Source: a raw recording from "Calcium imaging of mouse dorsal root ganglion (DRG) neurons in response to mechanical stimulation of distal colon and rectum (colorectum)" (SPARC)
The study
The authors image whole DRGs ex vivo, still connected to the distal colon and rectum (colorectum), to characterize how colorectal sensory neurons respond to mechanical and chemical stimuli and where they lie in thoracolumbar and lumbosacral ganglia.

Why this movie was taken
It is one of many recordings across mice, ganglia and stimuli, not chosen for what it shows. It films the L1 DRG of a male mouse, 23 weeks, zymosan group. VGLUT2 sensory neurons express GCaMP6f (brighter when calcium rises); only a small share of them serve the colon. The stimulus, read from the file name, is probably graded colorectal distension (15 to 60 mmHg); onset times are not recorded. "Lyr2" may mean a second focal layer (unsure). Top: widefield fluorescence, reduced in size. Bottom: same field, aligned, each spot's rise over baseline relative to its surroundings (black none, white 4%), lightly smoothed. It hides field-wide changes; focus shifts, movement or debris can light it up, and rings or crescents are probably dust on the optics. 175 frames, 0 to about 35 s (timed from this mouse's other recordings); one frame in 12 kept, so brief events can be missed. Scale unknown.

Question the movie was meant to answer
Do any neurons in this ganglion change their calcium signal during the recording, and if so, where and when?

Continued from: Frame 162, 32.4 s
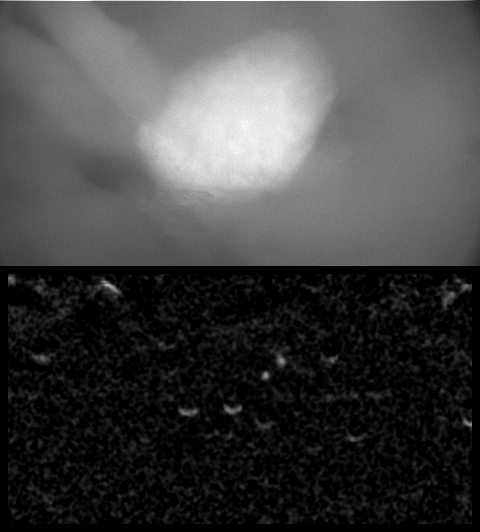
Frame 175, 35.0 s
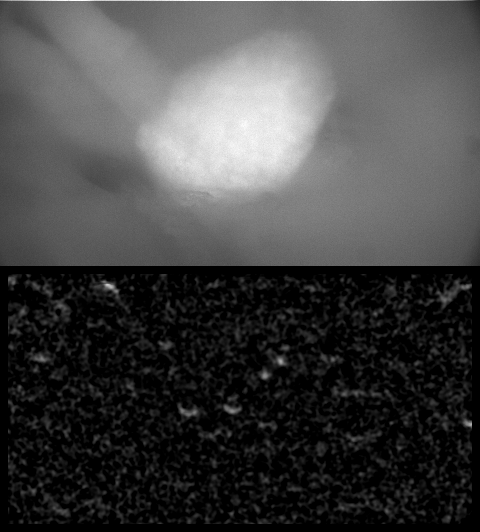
Both sustained neurons still have raised calcium when the recording ends at 35.0 s, nearly 22 s after recruitment. The soma nearer the nerve bundles stays at its reduced level: it rises slightly to about 33.2 s, dips by 34.4 s and partly recovers by the end, wavering around 2% while its partner holds steady. The ganglion lies still at its starting position, so movement explains the wavering poorly; small changes in firing rate would fit, within the noise of a weak signal. The last frame is grainier, so I do not interpret its smaller differences.

No other neuron convincingly joins. In this L1 ganglion, a few neurons fired early or in repeated bursts, and two kept calcium raised for most of the recording. Four held shifts of growing size probably mark the distension steps, and the pair neither began with a step nor stopped after the last one. Only the mid-ganglion neuron's later bursts fell inside the steps. Colonic drive therefore remains unproven, and ongoing spontaneous firing is the simpler reading for the sustained pair.

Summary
The L1 ganglion holds sensory neuron somata, and spikes arriving from the periphery or arising locally open their calcium channels and brighten GCaMP6f. About five neurons did this visibly. One in mid-ganglion fired repeatedly, peaking at 4.8, 7.8, 16.6 and 22.5 s. A deeper one, already bright at rest, rose weakly at about 2 s and again later. A third peaked near 10.9 s and had mostly faded by about 13 s. Two neighbours then loaded with calcium between 10.7 and 13.1 s and stayed raised to 35.0 s, probably by continued firing. The brighter of these, nearer the nerve bundles, lost about 40% of its signal between 26 and 31 s and stayed lower. The ganglion also shifted four times, from about 6.5, 13.0, 19.5 and 25.9 s. Each shift was held for nearly 5 s and was larger than the last, probably because graded distension pulled on the attached nerve.

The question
Yes, some neurons changed their calcium. The sustained pair, toward the end away from the nerve bundles, is the clearest case: absent at 0.0 s and present at 35.0 s with the ganglion in the same position. The mid-ganglion bursts and the 8.7 to 13 s transient are also convincing, and the deeper neuron is probable. Whether the colon drove any of them is not settled. The shifts resemble published 5 s steps of 15 to 60 mmHg (PMC6513768); two other recordings of this ganglion named as distension show the same staircase, and one named as mucosal shear does not. Against that timing, the pair switched on late in and after the first step and outlasted the last. In the shear recording, the pair's softer cell and the 10.9 s responder were also active, so their activity does not need distension. Skipped frames, hidden field-wide changes and movement limit detection.

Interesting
1. The tissue movement may report the stimulus. Four shifts of evenly growing size about 6.5 s apart would give the missing onset times. Confidence is high for the staircase, moderate for its cause. A recorded pressure trace would test it.

2. The mid-ganglion neuron had one clear peak in each of the first three held shifts and perhaps a faint one in the fourth, but it also fired before any shift, and its later peaks shrank as the shifts grew. Partial distension drive with fatigue, or spontaneous bursting, would fit. Confidence is high that it is one cell, low for the cause. Repeated steps of one pressure, with unstimulated controls, would test it.

3. The pair stayed active for more than 20 s, side by side, and only one cell slowed. Independent tonic firing, shared input or coupling would fit; in other work, colonic inflammation increases coupling among satellite glia (PMC4602093). Confidence is high for the separate time courses, low for coupling. Gap-junction blockers and retrograde tracing from the colon could separate these.

